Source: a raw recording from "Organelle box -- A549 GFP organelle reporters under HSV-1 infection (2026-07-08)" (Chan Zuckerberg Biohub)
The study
The archive films live A549 human lung adenocarcinoma cells, each well carrying one GFP-tagged organelle marker, either uninfected or infected with mCherry-tagged herpes simplex virus 1 (HSV-1) at MOI 3, on a spinning-disk confocal every 3 h.

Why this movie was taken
It is one field of the uninfected control (well A2), one of 18 control fields for this marker; 32 other fields were infected. It was not chosen for what it shows and may be uneventful. Top left: GFP-TOMM20, mitochondrial outer membrane, maximum projection that may not span the cells' whole depth. Top right: label-free phase, one plane. Bottom left: the virus's mCherry channel, one plane; no virus was added to this well. Bottom right: Hoechst (DNA), one plane. Seven frames, at 0, 3, 6, 9, 12, 15 and 18 h after virus was added to the infected wells; 0.351 µm per pixel. Fluorescence is reduced in size and shown at fixed contrast with gamma 0.7, so the brightest parts can saturate. Bleaching, drift and focus are uncorrected. Cells can move, divide or detach unseen between frames.

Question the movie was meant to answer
Without virus, what do the mitochondria, nuclei and cells of this field look like over 18 h, as a baseline for infected wells?

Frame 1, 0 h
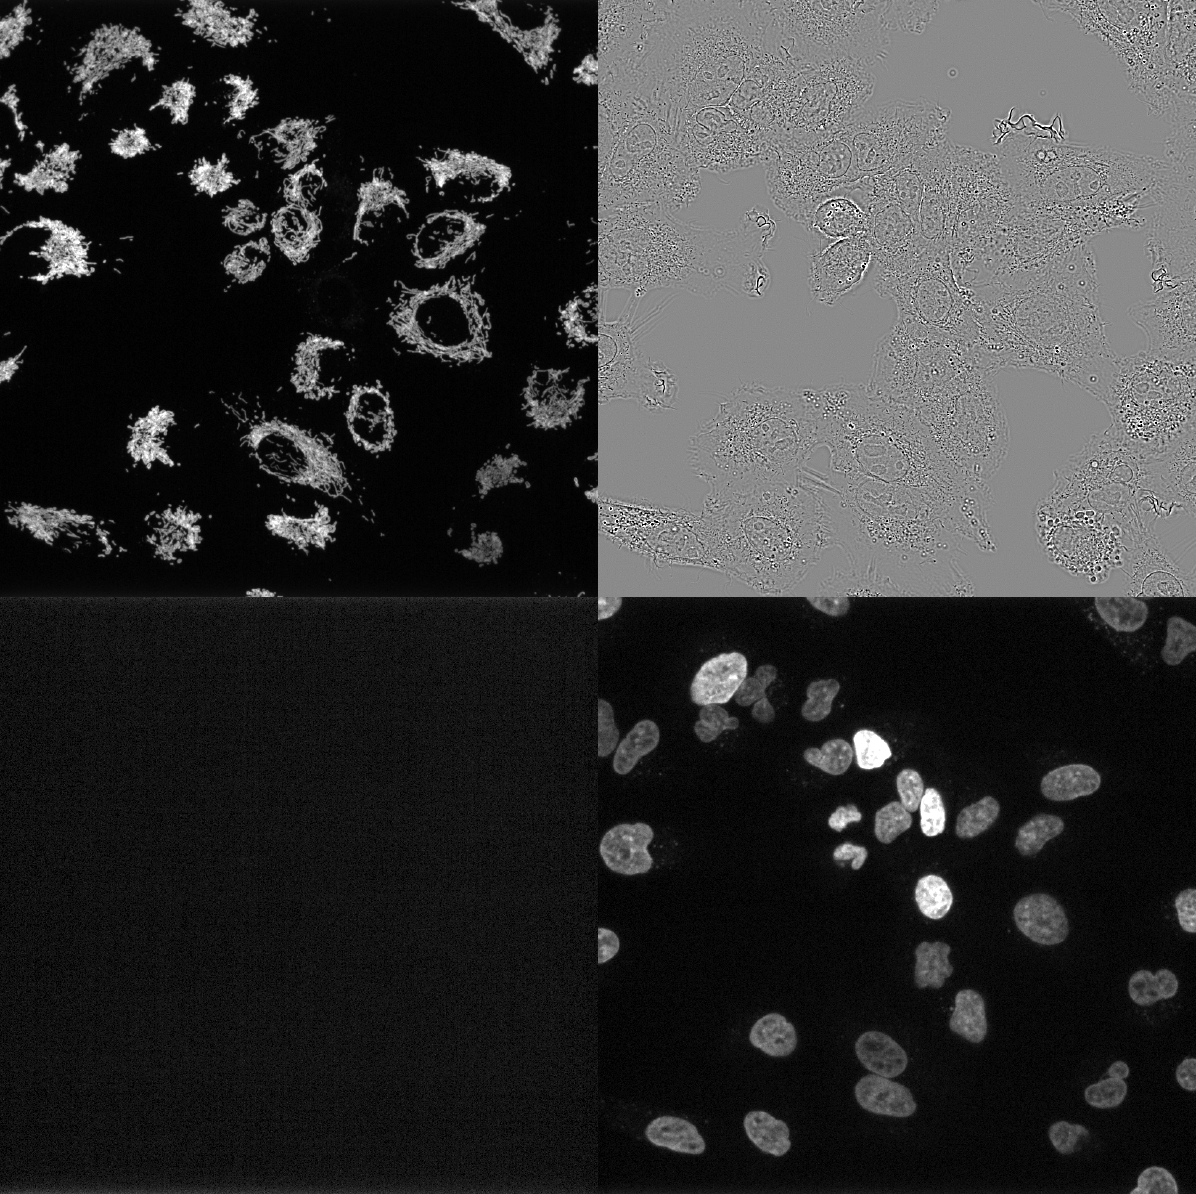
These are A549 lung adenocarcinoma cells, epithelial cells that spread, crawl and divide on the dish, here in flat, touching patches with bare gaps between them. GFP-TOMM20, part of the import machinery on the mitochondrial outer membrane, outlines the organelles that make much of the cell's ATP and relay antiviral and death signals. Mitochondria move along microtubules while fusion and fission set their length. HSV-1 replicates in the nucleus and, in other work, disturbs both compartments; this uninfected well shows what 18 h of culture does alone.

At the start most cells look healthy. Their mitochondria gather near the nucleus, as threads ringing it in some cells and as dense crescents or short pieces to one side in others, so shape already varies without virus. Two central cells have Hoechst-bright nuclei but almost no GFP-TOMM20, probably from low expression of the tag; similarly bright nuclei elsewhere sit in ordinary networks, so the two traits are not tightly linked. Two small, rounded, adjoining cells with compact, bright nuclei and separate mitochondrial sets are probably daughters just out of mitosis. Several nuclei are lobed or notched, which is common in cancer lines, and Hoechst brightness varies widely, perhaps through DNA content, compaction or dye uptake. A few cells toward one edge of the field are packed with vesicles or vacuoles, possibly from stress. The mCherry channel shows only background, as expected.

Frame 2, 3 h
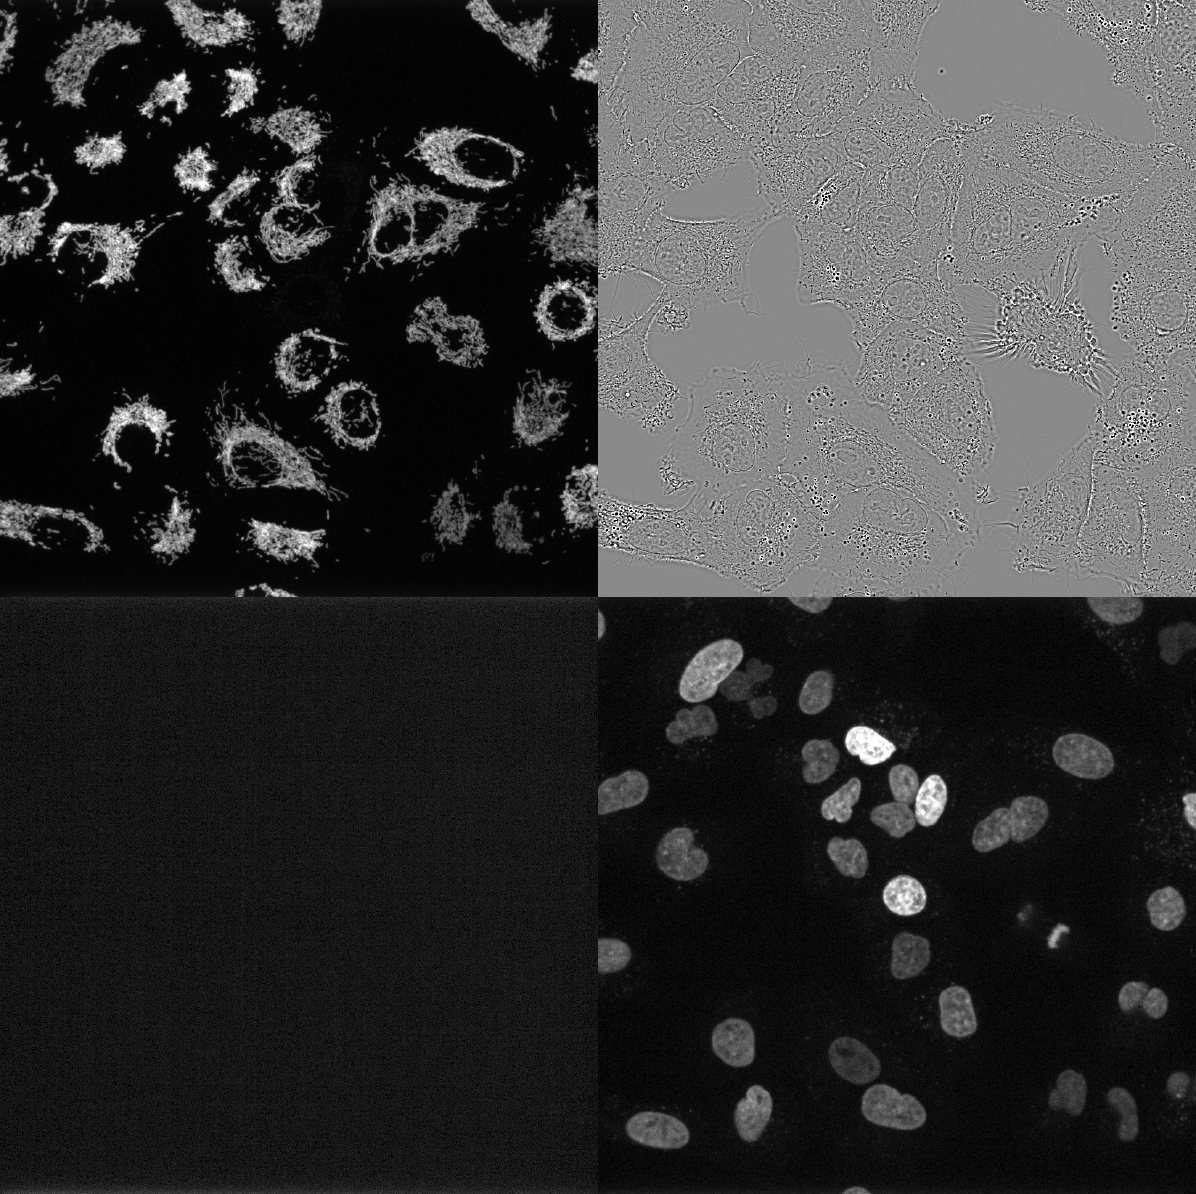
One cell is splitting in two. Three hours ago it was flat, with a large nucleus ringed by mitochondria; now its body has pulled in, leaving straight retraction fibres anchored to the dish. Its chromatin is a compact bright bar plus a fainter mass across the cell, probably separated sister sets at different heights, which fits late anaphase or telophase. GFP-TOMM20 threads fill both lobes of the waisted cell, so each daughter will probably inherit mitochondria.

The suspected daughter pair supports the earlier reading: both have flattened, their nuclei have enlarged and dimmed as chromatin probably decondensed, and their mitochondria now form crescents. To their side, two nuclei have come together inside what looks like one mitochondrial network; overlapping neighbours seem likelier than fusion. The most vacuole-packed area now holds flatter cells with fewer vacuoles, so that stress, if it was stress, may be reversible. mCherry remains at background.

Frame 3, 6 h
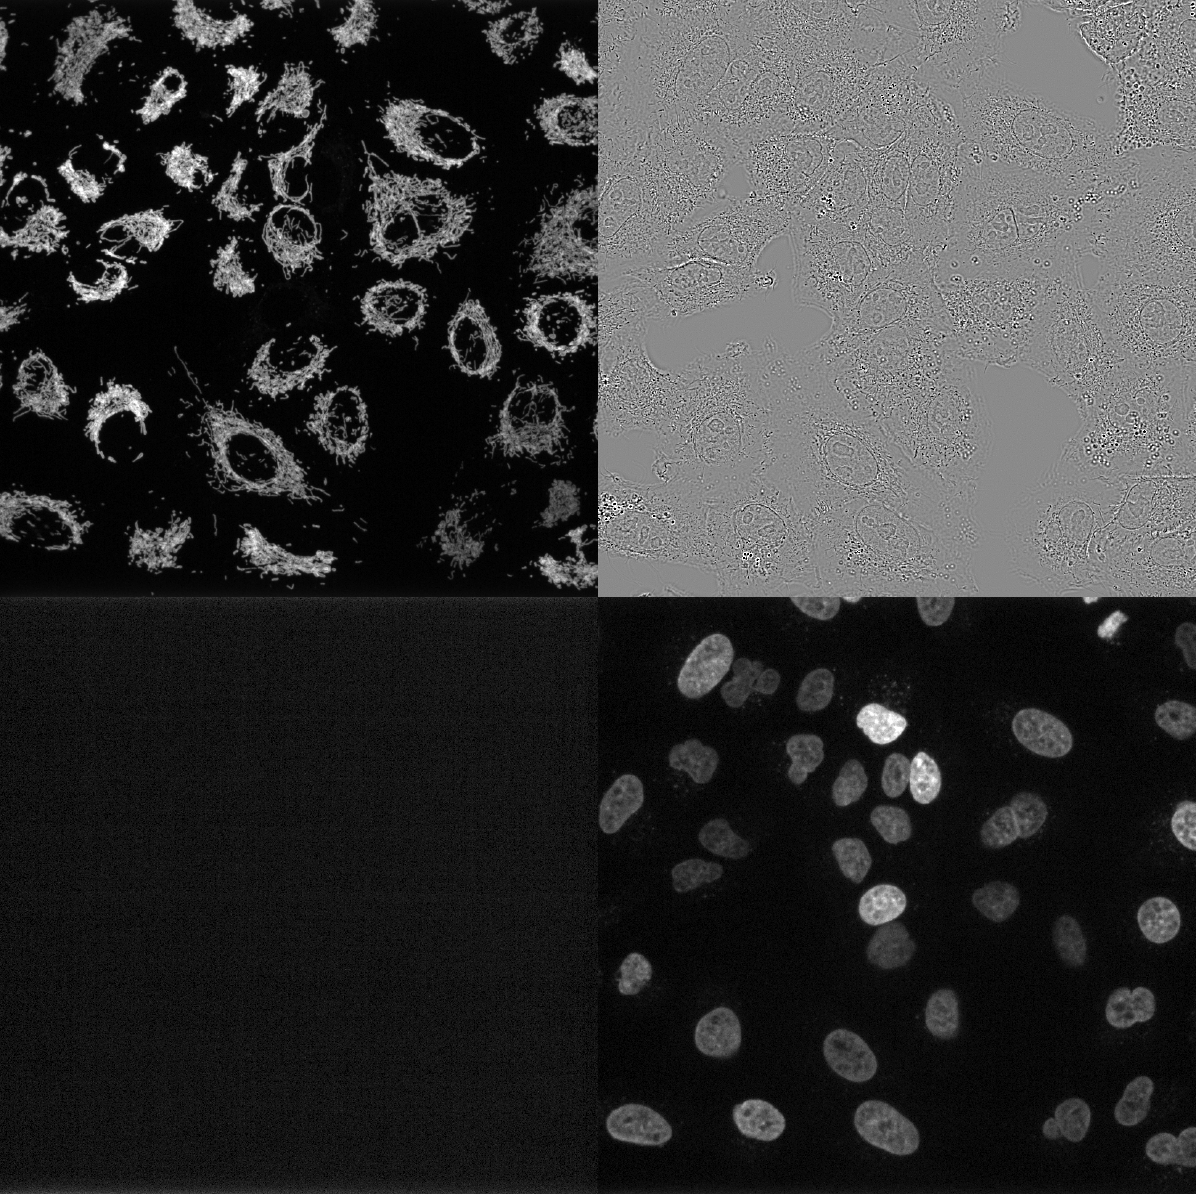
The cell caught dividing at 3 h has become two interphase daughters. Both have respread against the dish, with rounded, dim nuclei that have probably decondensed, and each has a ring of GFP-TOMM20 threads around its nucleus. This supports the late-division reading and shows that both inherited mitochondria, which had regrouped around the nuclei within 3 h.

Elsewhere, a cell with one large, notched nucleus has been replaced by two adjoining cells with smaller nuclei and separate mitochondrial sets, probably through a division missed between frames. Near the field's edge, a contracted cell holds a compact chromatin bar surrounded by mitochondria, probably a metaphase plate seen edge-on. As cells divide and spread, the bare gaps shrink.

The paired nuclei still share what looks like one mitochondrial network, so a binucleate cell is now more plausible than my overlapping-neighbours reading, though no membrane label settles it. mCherry stays at background.

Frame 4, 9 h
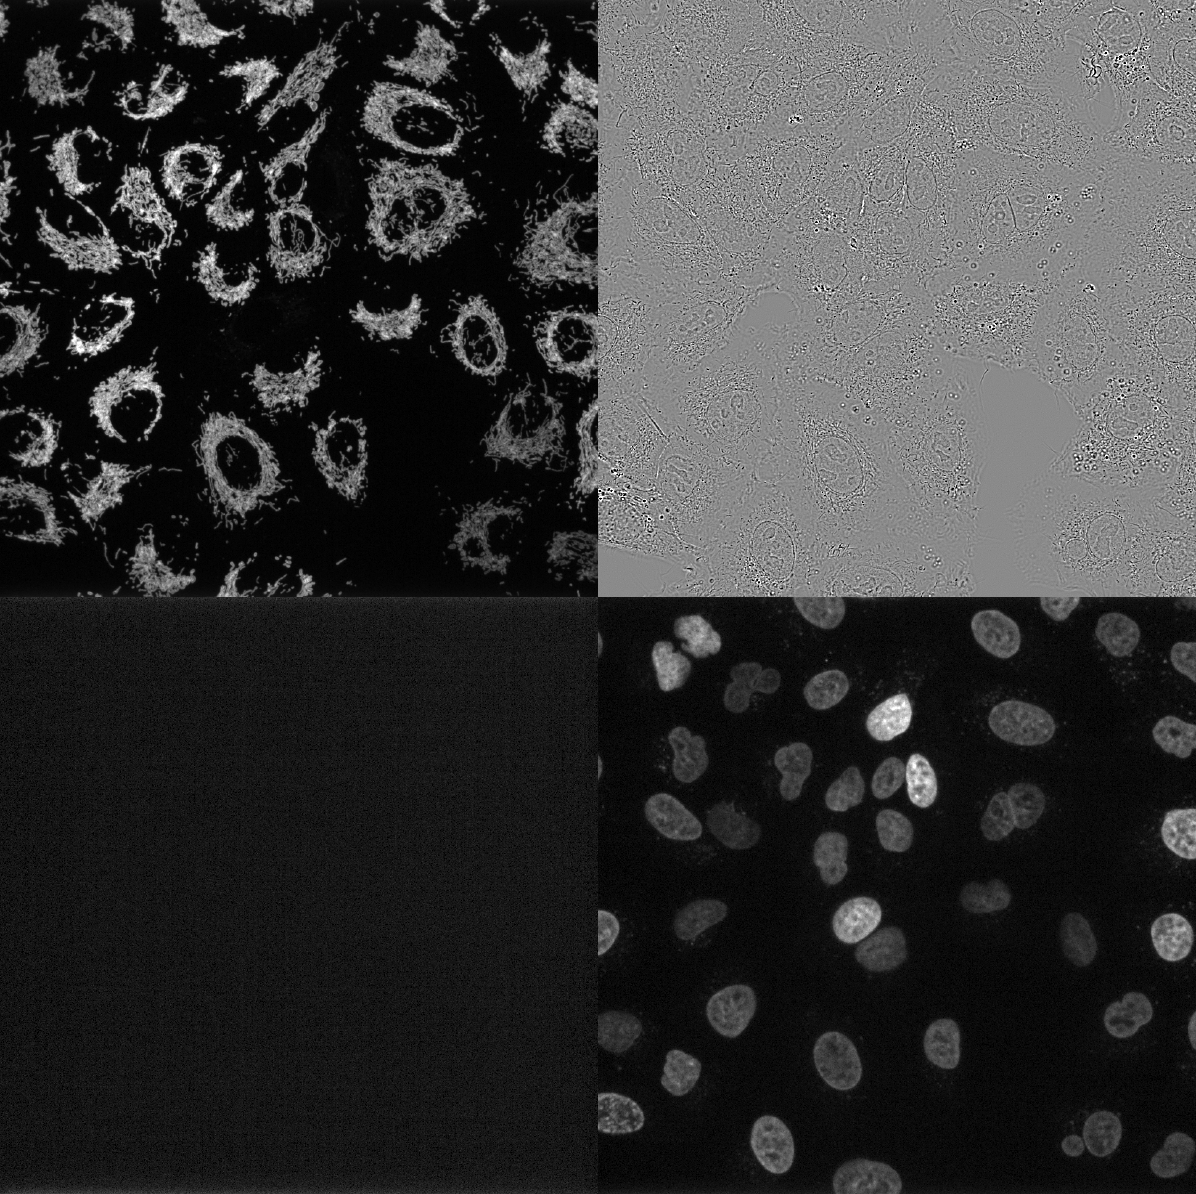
The cells keep dividing and spreading. Where one large, bright nucleus lay within a broad mitochondrial network, two smaller, notched nuclei now lie side by side, each with its own GFP-TOMM20 cluster: probably daughters of a division missed between frames. The metaphase-like bar is gone and interphase nuclei lie nearby, consistent with completed mitosis, but cells also move in from the edge, so I cannot pair its daughters.

Spreading has closed one gap and reduced another to a sliver, while the largest, about 2,000 µm², has not yet narrowed. Mitochondria keep rearranging: one daughter of the 3 h division has turned its perinuclear ring into a one-sided crescent, and the network around the paired nuclei now looks made of shorter pieces, perhaps through fission, though focus could contribute. That pair remains together, which favours one binucleate cell.

Elsewhere, a Hoechst-positive body about 8 µm across, roughly half as wide as the nucleus beside it, now stands clearly apart, and mitochondria wrap it, so it lies inside that cell. It is large for a micronucleus (a fifth to a twentieth of a normal nucleus, PMC8371933), so a nuclear lobe joined outside the plane is also possible. Such irregularities, like the persistent vacuoles, arise here without virus; mCherry stays at background.

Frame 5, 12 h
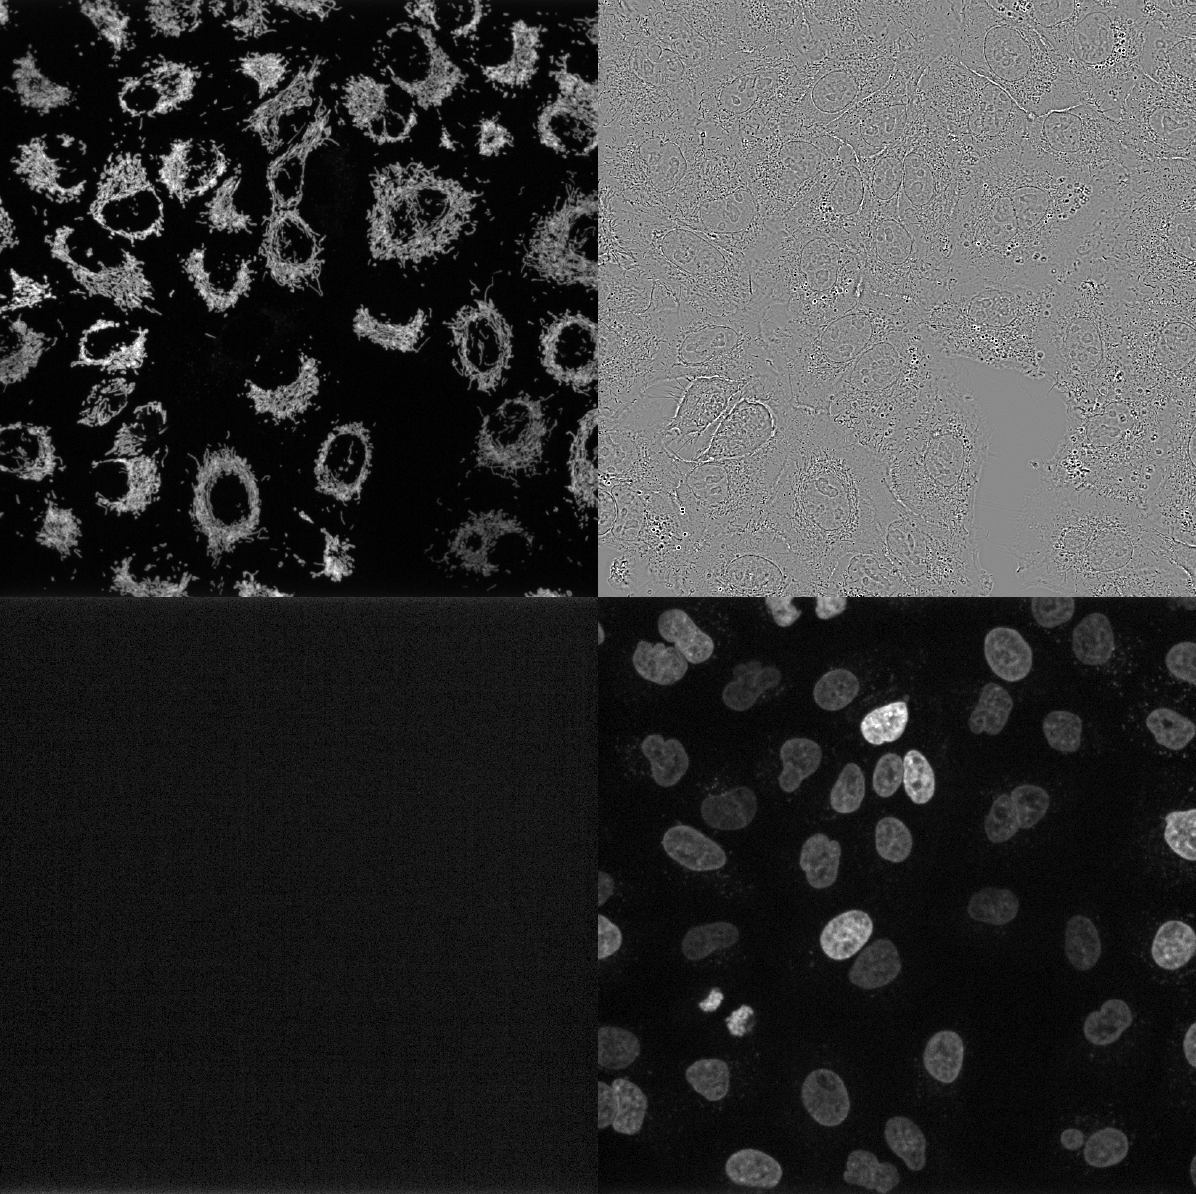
Division drives this field faster now, with signs of at least four since 9 h. One cell that had a rounded nucleus beside a mitochondrial crescent is in telophase: its body is pinched into two lobes with a deep cleft between them, and each holds a small, bright, condensed chromatin mass. GFP-TOMM20 threads, sparser and less clustered than in interphase, lie in both lobes, so each daughter inherits mitochondria before they regroup around the nuclei.

Three other cells have probably finished divisions missed between frames. Where one large nucleus sat in a broad mitochondrial ring, two smaller nuclei lie apart with separate mitochondrial sets, one much more compact; a bright spot on the border between them may be a midbody. At one edge, a large nucleus has given way to two small, bright nuclei that look freshly re-formed, with loose mitochondria around each. At the opposite edge, another large nucleus has become two. The notched nuclei I called daughters at 9 h have enlarged and dimmed, as expected if their chromatin is decondensing.

The paired nuclei still share one network, and the small Hoechst-positive body still lies beside its nucleus, so neither was a passing overlap. Neighbours spread into the largest gap, which has begun to narrow, and mCherry stays at background.

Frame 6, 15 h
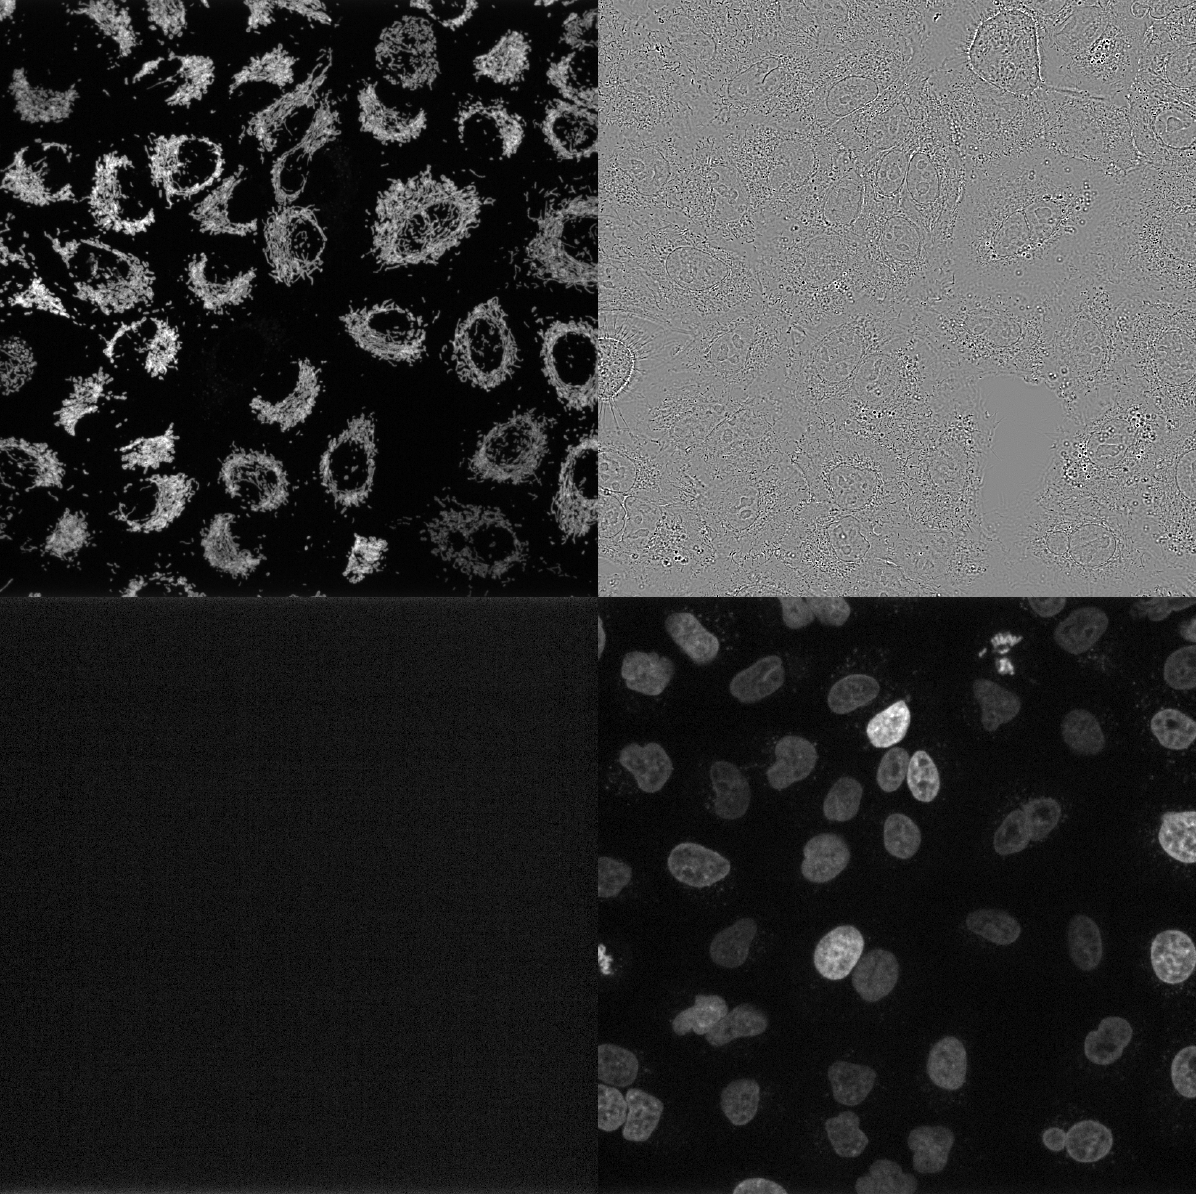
Divisions continue, at different stages. The telophase cell has become two flat daughters with adjoining, dimmer, lobed nuclei that have probably re-formed envelopes and decondensed. Their GFP-TOMM20 clusters lie on opposite outer sides, so each inherited mitochondria. A large nucleus within a broad mitochondrial ring has been replaced by two smaller nuclei, each with its own mitochondrial set, probably a division missed between frames.

Two other cells have rounded up, their mitochondria dispersed as short pieces, as in other mitotic cells, where Drp1-driven fission aids partitioning (PMC8595210). One, cut by the field's edge, has condensed chromatin and retraction fibres. In the other, two chromatin clumps lie about 9 µm apart, with a small piece between them and another to one side: perhaps anaphase with lagging chromosomes, or misaligned chromosomes before anaphase.

The compact mitochondrial set of the probable 12 h daughter has opened into a partial ring, and another cell's crescent has become a full ring, so these shapes interconvert without virus. One nucleus that had looked like several separate lobes since 0 h is now a single folded oval, so nuclear lobes can regroup within an interphase cell. The paired nuclei persist, as does the small Hoechst-positive body, now touching its nucleus; the main gap shrinks, and mCherry stays at background.

